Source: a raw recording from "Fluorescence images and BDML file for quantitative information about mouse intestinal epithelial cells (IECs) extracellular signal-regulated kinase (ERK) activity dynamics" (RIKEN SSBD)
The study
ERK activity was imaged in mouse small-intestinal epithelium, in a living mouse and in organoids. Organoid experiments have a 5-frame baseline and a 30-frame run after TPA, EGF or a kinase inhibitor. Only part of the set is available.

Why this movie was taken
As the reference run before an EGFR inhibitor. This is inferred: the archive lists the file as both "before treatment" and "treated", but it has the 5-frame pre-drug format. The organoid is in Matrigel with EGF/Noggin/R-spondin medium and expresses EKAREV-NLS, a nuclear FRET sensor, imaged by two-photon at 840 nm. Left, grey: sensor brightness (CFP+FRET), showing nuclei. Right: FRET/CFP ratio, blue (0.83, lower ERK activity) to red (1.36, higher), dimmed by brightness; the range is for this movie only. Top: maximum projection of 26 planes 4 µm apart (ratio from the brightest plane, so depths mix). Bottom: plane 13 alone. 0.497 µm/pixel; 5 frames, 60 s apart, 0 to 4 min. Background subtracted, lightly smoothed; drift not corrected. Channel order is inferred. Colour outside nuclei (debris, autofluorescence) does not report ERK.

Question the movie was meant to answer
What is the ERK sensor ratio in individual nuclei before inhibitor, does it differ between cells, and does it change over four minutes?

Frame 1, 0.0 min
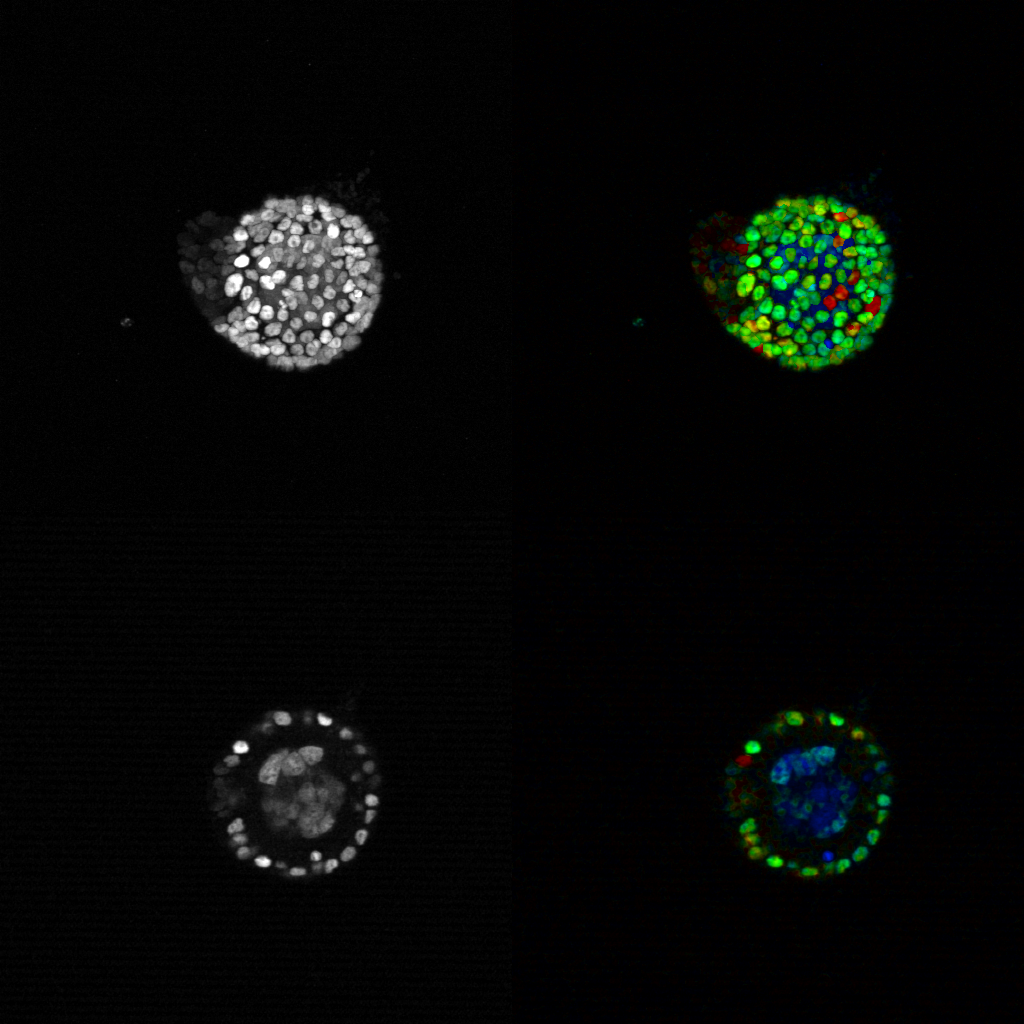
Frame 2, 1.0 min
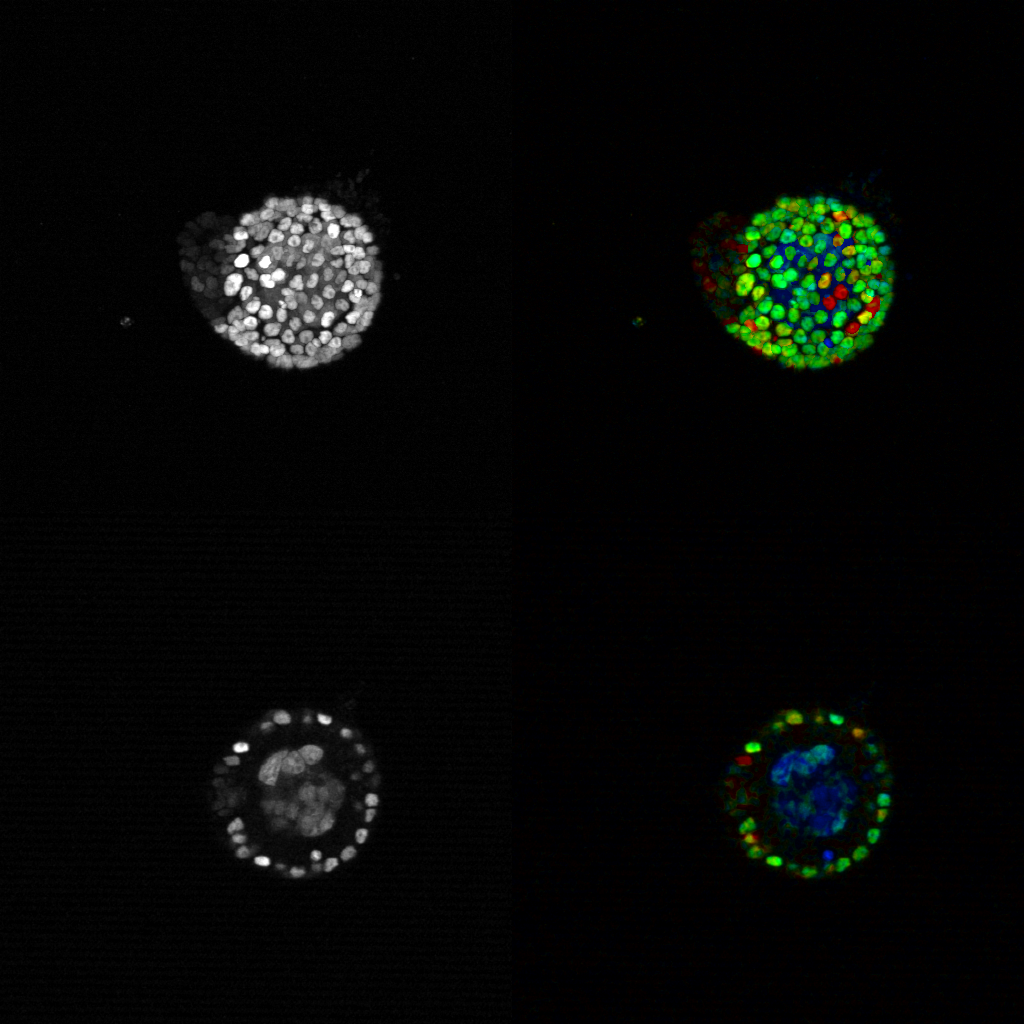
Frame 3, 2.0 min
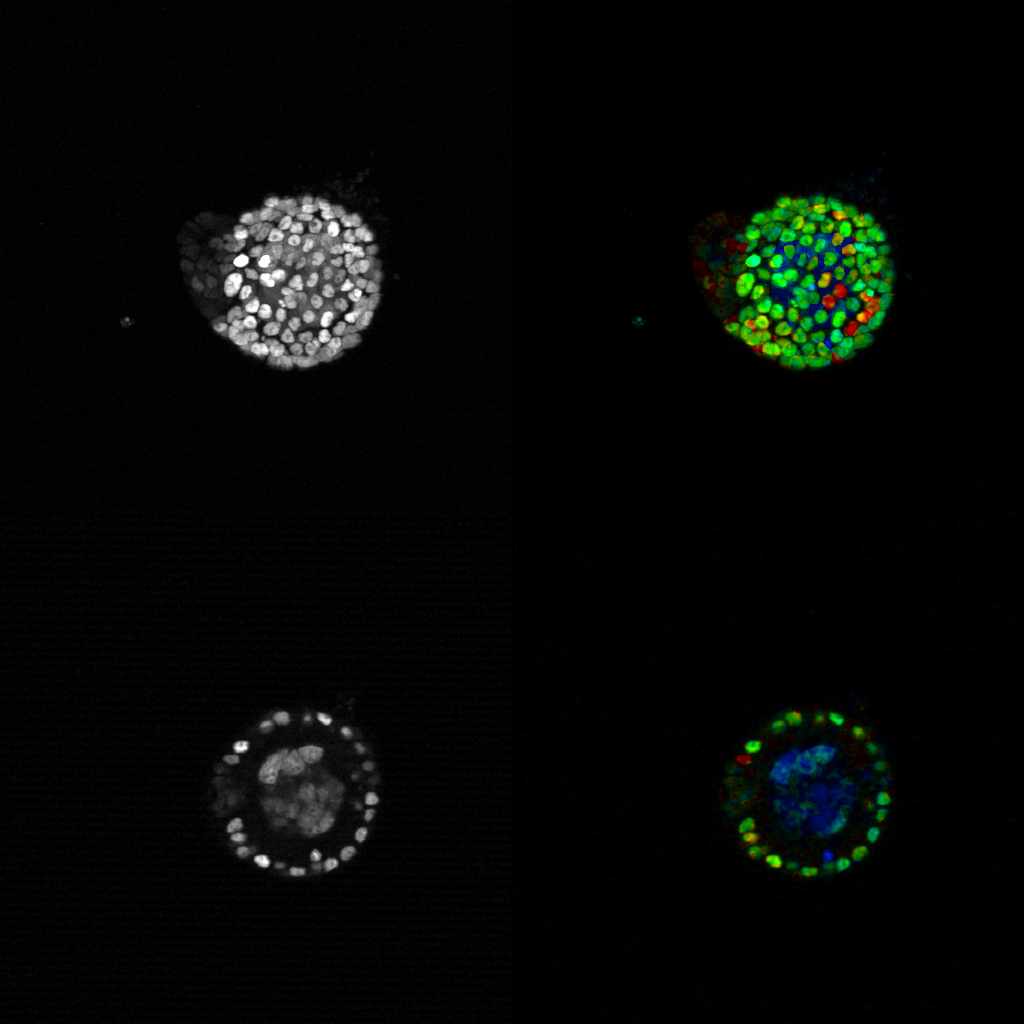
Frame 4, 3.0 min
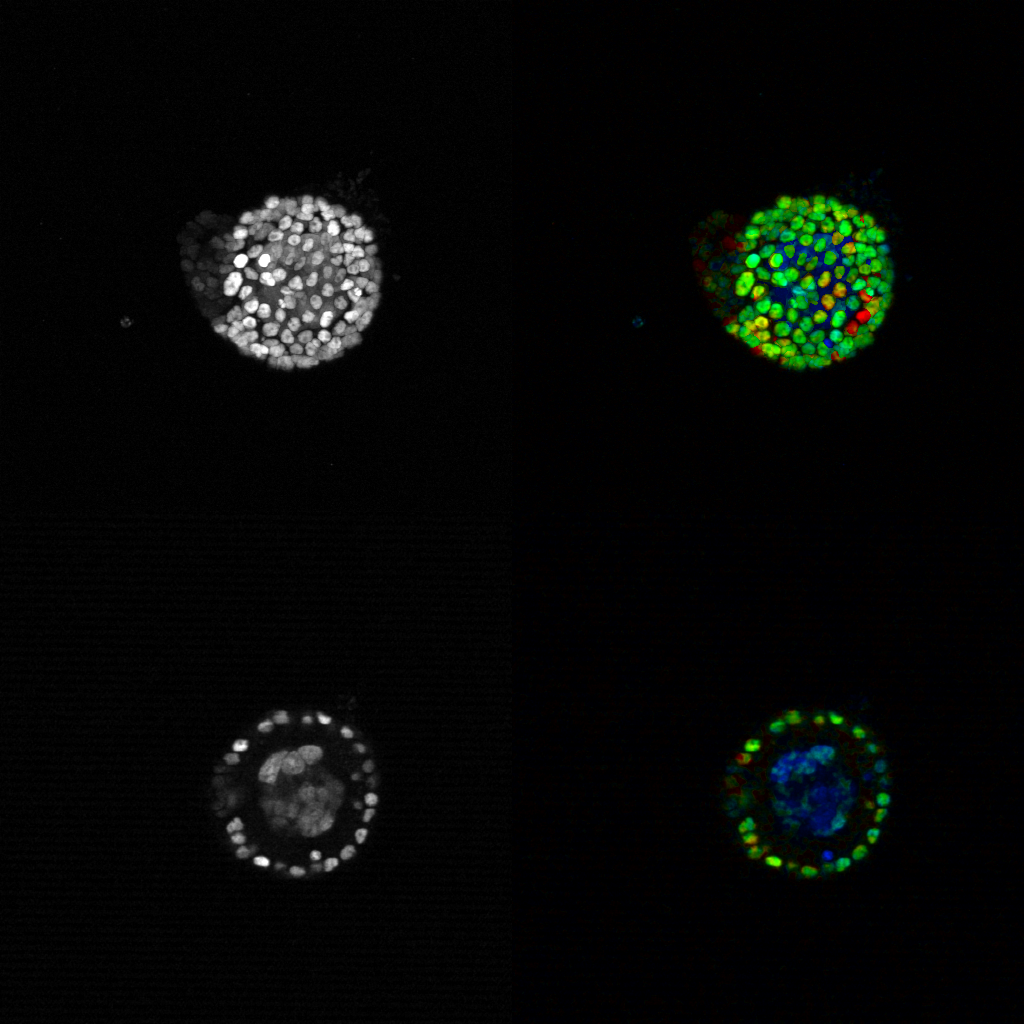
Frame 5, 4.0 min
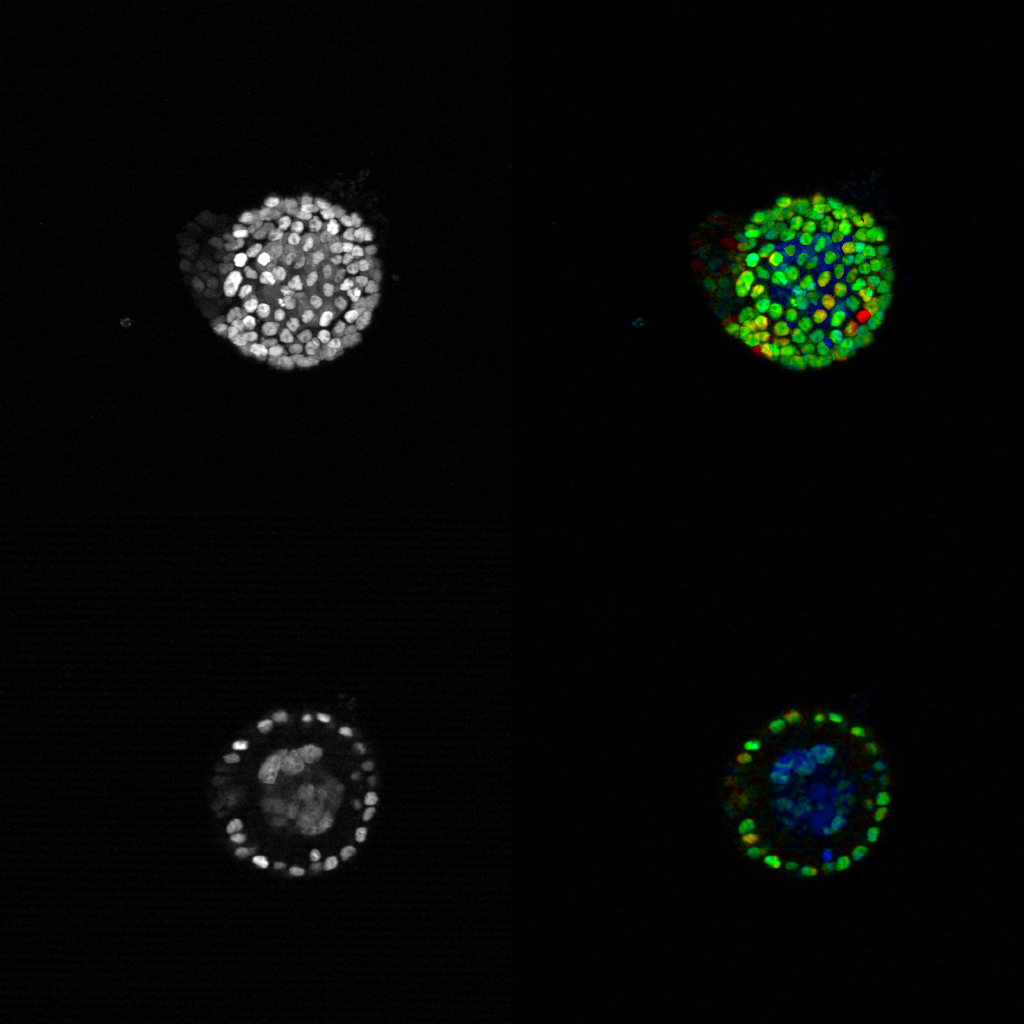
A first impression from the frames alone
Many high nuclei wind down with too few replacements: the baseline may be relaxing. By the measurements in the notes, strongly high nuclei fall from about 8-10 of 82 at 0-2 min to 2 at 4 min, while the mid-range median barely moves. Independent pulses at steady state should be replaced by new ones. A decline in the high tail alone could be a chance fluctuation, or decay of activity triggered shortly before recording by handling, medium or temperature change, or the first laser exposure. This matters because the same loss of the high tail is the expected effect of the EGFR inhibitor.

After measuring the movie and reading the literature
Fewer high-ERK nuclei by four minutes, cause undecided
In one untreated gut organoid the nuclei with the strongest ERK sensor signal drop from 7 to 2 of about 109 in four minutes, but this depends on a strict cut-off, is at most borderline statistically, and does not appear in either of two other untreated organoids, so chance is the leading but unproven explanation.

In one untreated mouse gut organoid, the most strongly ERK-active nuclei become fewer over four minutes. Above a ratio of 1.25, 7, 9, 9, 4 and 2 of 109 followed nuclei are high; 6 of the 7 initially high ones are lost, and no new ones enter in the last two frames. Detecting nuclei afresh in each frame gives the same fall. High nuclei keep their brightness while their ratio falls, and drift is about two pixels, so bleaching and gross focus change are unlikely.

Three limits come first. The fall depends on the cut-off: above 1.18 there is none (12, 14, 14, 11, 13), and the population median is flat. The counts come from a projection that mixes depths, and the single plane did not confirm the fall (only 1, 2, 1, 0, 0 high of 49). No raw stack was available to settle that. Statistically it is borderline: p=0.046 at 1.25, 0.06 to 0.16 at four other cut-offs, and 0.10 to 0.35 after allowing for choice of cut-off.

Is the tissue relaxing from a disturbance? For this organoid I cannot tell. As a general property of baselines it has no support: 0 of 2 other untreated movies fall. One rises (14 to 24 of 68 nuclei, p=0.004), the other shows no significant trend (16 to 21 of 71, p=0.20). A Wnt-activated baseline falls numerically at strict cut-offs (17 to 12, or 12 to 10, p=0.61, depending on how nuclei are picked), which counts somewhat against me. The method does see a true loss: after EGFR inhibitor in the one such movie, the strict count goes from 10-17 to 0-1 and stays there.

My leading explanation is a chance dip among a few pulsing cells, at about 55%. The source study reports spontaneous, apparently stochastic pulses in most cells in this medium (PMC5988836), and the high nuclei here are at different phases, one still rising. But strictly independent pulses give such a drop 10% of the time if they last 6 minutes and only 1% if they last 15, and I could not find their numerical duration in the text. So decay of a session-specific stimulus (about 18%), a local group of cells ending together (15%) and a technical cause (10%) stay open.

Seen: a fall in projected high ratios in one organoid. Untested: cause, and whether the count recovers. Nothing new remains beyond the caution that five frames cannot fix an organoid's pulse rate.

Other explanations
1. Decay of activity triggered in this session (handling, medium, temperature, first laser exposure): about 0.18. For: many losses, 0 late entries, too fast for long independent pulses. Against: flat median, one nucleus still rising, 0 of 2 other untreated baselines fall. No test of trigger or laser dose is possible.
2. Correlated local group of pulsing cells ending together, so fewer independent events: about 0.15. For: several high nuclei lie at lower right with staggered peaks. Against: clustering only at one radius (8 pairs within 25 px against 4.1, p=0.049; p=0.13 and 0.23 at 20 and 30 px); neighbour correlation p=0.25; fall also outside it (3, 5, 3, 1, 0 of 79); paper says propagation was not observed in ENR medium.
3. Technical (projection mixing depths, hue decoding, cut-off selection): about 0.10. For: no fall at 1.14-1.18 and no single-plane confirmation. Against: stable brightness and drift.
4. Early drug effect (archive also lists the file as treated): about 0.02; 5-frame format argues against, not testable.

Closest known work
PMC5988836 (opened): nearest; same sensor, organoids and medium; reports stochastic pulses in ENR and their reduction by EGFR inhibitor. Left over: the 4-min fall in number of high nuclei in one baseline, which is not established as more than fluctuation.
PMC6387119 (opened by keyword): ERK imaging review; passages seen say nothing on baseline decay.
PMC7395546 (opened by keyword): pulses in human epidermal cells; passages seen say nothing on it.
PMC4337632 (abstract only): radial ERK propagation bursts in mouse skin; different tissue.
PMC5112504 (abstract only): stretch-induced ERK activation in bladder; a precedent for mechanical triggering only.

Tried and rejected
Watershed segmentation merged or missed nuclei; replaced by spot detection with local photometry. Travelling wave at lower right: visible stagger but spatial tests weak. Plane 13 as independent check: failed to confirm, too few usable nuclei. Neighbour correlation in the other three baselines (p about 0.02-0.03) not pursued: overlapping nuclei in projection could produce it, but it also may mean that nuclei are not independent. Pulse model uses assumed durations. TPA movie opened, not analysed. My first estimate of 0.80 for chance was too high given the pulse model and was lowered.

